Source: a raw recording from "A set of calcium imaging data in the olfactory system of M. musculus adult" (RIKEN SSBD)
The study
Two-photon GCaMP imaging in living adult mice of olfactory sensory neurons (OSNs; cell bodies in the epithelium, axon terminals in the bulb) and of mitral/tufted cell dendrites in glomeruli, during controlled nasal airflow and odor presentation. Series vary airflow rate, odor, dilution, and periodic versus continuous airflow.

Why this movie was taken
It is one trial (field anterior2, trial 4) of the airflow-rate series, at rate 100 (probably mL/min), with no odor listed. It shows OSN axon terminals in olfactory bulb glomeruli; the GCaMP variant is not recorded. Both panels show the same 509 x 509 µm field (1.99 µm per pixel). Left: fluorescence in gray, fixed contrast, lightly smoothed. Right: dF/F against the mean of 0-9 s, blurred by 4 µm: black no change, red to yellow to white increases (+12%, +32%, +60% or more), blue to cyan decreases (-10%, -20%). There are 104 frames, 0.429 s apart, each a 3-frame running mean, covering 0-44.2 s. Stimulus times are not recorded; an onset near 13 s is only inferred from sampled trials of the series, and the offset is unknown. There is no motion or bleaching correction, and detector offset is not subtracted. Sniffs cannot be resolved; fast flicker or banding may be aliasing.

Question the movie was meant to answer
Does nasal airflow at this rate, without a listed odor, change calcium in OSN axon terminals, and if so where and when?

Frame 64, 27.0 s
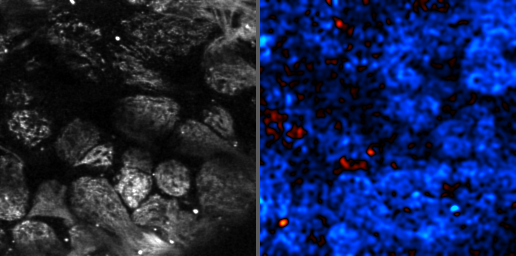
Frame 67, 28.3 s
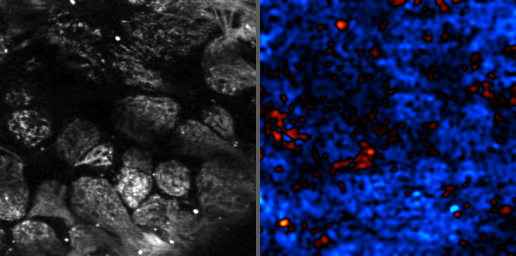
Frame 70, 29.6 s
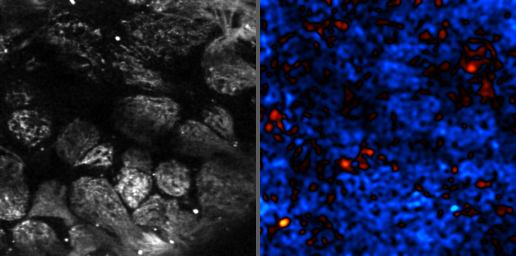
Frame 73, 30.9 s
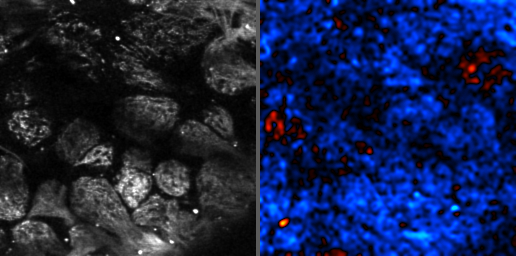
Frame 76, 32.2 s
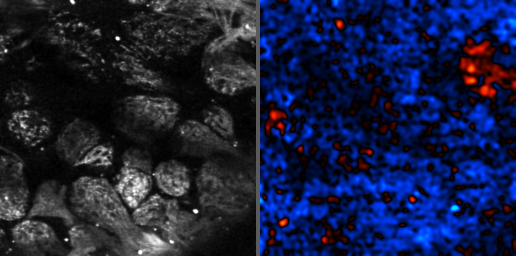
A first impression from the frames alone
One glomerulus goes from below baseline to a late elevation lasting about 10 s, after the early responders have faded. Seen: this glomerulus is about -12% near 22 s and still -9% at 27 s. It recovers through 28-31 s, fills its outline by 33 s, stays near +8-11% until about 41 s, and breaks into a ring by 44.2 s. The bundles above it and the neighbouring glomeruli stay dim, so the rise is local. Established: axons sharing a receptor converge on one glomerulus, so a border-limited rise fits shared presynaptic calcium entry. Inference: it could be a response to airflow ending, rebound after reduced firing or presynaptic inhibition, a slow spontaneous event, or a receptor-specific delayed response. The build-up over several seconds and the long plateau are unlike the early responders in this trial.

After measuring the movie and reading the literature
One smell-nerve cluster brightens after the others fade
In a single recording of smell-nerve endings in a mouse brain, 1 of 18 measured clusters slowly brightened by about a fifth, starting roughly 13 seconds after airflow is thought to have begun and as the first responders faded; without repeats or stimulus times, the cause cannot be told.

The tests that would explain this event could not be run: no sibling trial opened and no stimulus times are recorded. What follows is one glomerulus in one trial.

Olfactory sensory neurons sharing a receptor send their axons to the same glomerulus (established), so a rise filling one glomerulus and stopping at its border reads most simply as one receptor type changing its input. That is what happens late here, in 1 of 18 measured glomeruli. It sinks with the whole field, bends upward at 26.2 s, reaches half its rise at 32 s, holds a plateau from about 33 to 41 s and declines. Relative to non-responding neighbours the plateau is +24%, and it stays between +21 and +25% whichever baseline or reference is used. None of 155 tiles elsewhere stays above +15%. Registration finds no meaningful drift, and brightening follows resting brightness, although fine texture rises about 5%. The rendering cannot have made it: the smoothing and 3-frame mean blur the signal by about a second, far less than the plateau, and the gray panel shows it without the dF/F color scale. The color scale did produce two errors in the first reading: an amplitude that is too small and a final 'ring' that vanishes when core and rim are measured.

The preceding dip is mostly shared by the entire field, dark areas included; this glomerulus is only about 3% lower. That weakens rebound from inhibition. Of three other glomeruli that were lower than the field, one clearly overshoots later, one stays low and one returns to about zero. Two that were never suppressed are also mildly raised late. The bend lies near the end of two early responders' decline, at 27.5 and 27.9 s, which hints that airflow ended around then. But one of those had been falling since 18 s, the recovery of the suppressed bottom glomerulus cannot be timed well, and the offset is being inferred from the responses themselves. A spontaneous event or a late trace odor fits about as well. I put an offset link at 35%, a spontaneous or ambient event at 37%.

The probable source paper could not be read. The nearest paper I opened, PMC6768483, shows a sensory glomerulus quiet during clean air and strongly active when the vacuum returns. Flow-linked input at the end of a clean-air period is therefore known; only the slow time course is left, and sibling trials would settle whether it repeats.

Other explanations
1. Spontaneous or ambient-odor event unrelated to airflow timing (about 37%). For: 1 glomerulus, 1 trial, slow stepped rise, no time marker. Against: 0 of 18 glomeruli exceed a 2-s mean of +5% before 13 s, but 13 s is too short to estimate the rate of rare events.
2. Delayed airflow response or late arrival of a trace odor (about 20%). For: receptor-specific, slow build-up. Against: begins about 13 s after the early responders. Not testable here.
3. Release from GABA-B/D2 presynaptic inhibition: a mechanism overlapping the offset account, so not added to the total. Against: specific dip only about 3%, and the field-wide fall also occurs in dark areas, so is probably partly optical or hemodynamic.
4. Optical artefact: focus, movement or blood volume (about 8%). For: the field-wide fall shows that some common change occurred, and texture rose about 5%. Against: no drift, sharp border, 0 of 155 tiles elsewhere above +15%. No inert label to close this.

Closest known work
PMC6768483 (opened), the nearest: mouse OSN input glomeruli during clean-air and vacuum switching. A ventral lateral glomerulus is quiet while clean air is delivered with the vacuum off, and strongly activated when vacuum returns; dorsal glomeruli show only mild suppression. Same: flow- or pressure-linked, glomerulus-specific OSN signals, including one when the clean-air period ends. Differs: different stimulus, and the passages read show no rise building over about 7 s and lasting about 10 s. What is left as new is only that slow time course, in one glomerulus and one trial.
PMC13116878 (opened): basal glomerular activity depends on spontaneous and airflow-evoked OSN firing; cites airflow responses in about 50% of glomeruli. Differs: steady maps, no late event in the passages read.
PMC7335155 (opened): mixture antagonism in OSN terminals; mentions GABA-B/D2 presynaptic suppression. Differs: odors, no late rise in the passages read.
PMC4585128 (opened): no match for the words searched. PMC9352350 (opened): no relevant late response in the passages read.
PMC7744328: not available. PMC3578271: abstract only; onset and offset coding in juxtaglomerular neurons, a different cell type.

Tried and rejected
Motion (no shift); saturation or repeated frames (none); choice of baseline, reference or pixels (rise survives all); late ring (core equals rim); deep suppression of this glomerulus (mostly field-wide); a rule that suppressed glomeruli rebound (1 clear overshoot among 3 others); synchronous switching of three glomeruli as proof of offset (bottom glomerulus's bend too uncertain); sibling trials (refused). Withdrawn from my first draft: that the two clearest late elevations include a strongly suppressed glomerulus (by size the second is the unsuppressed mesh glomerulus, +8.1%), and that every tile above +13.1% lies here as 10 tiles (one of the 10 is +13.0%, and a left-edge tile is +13.1%).

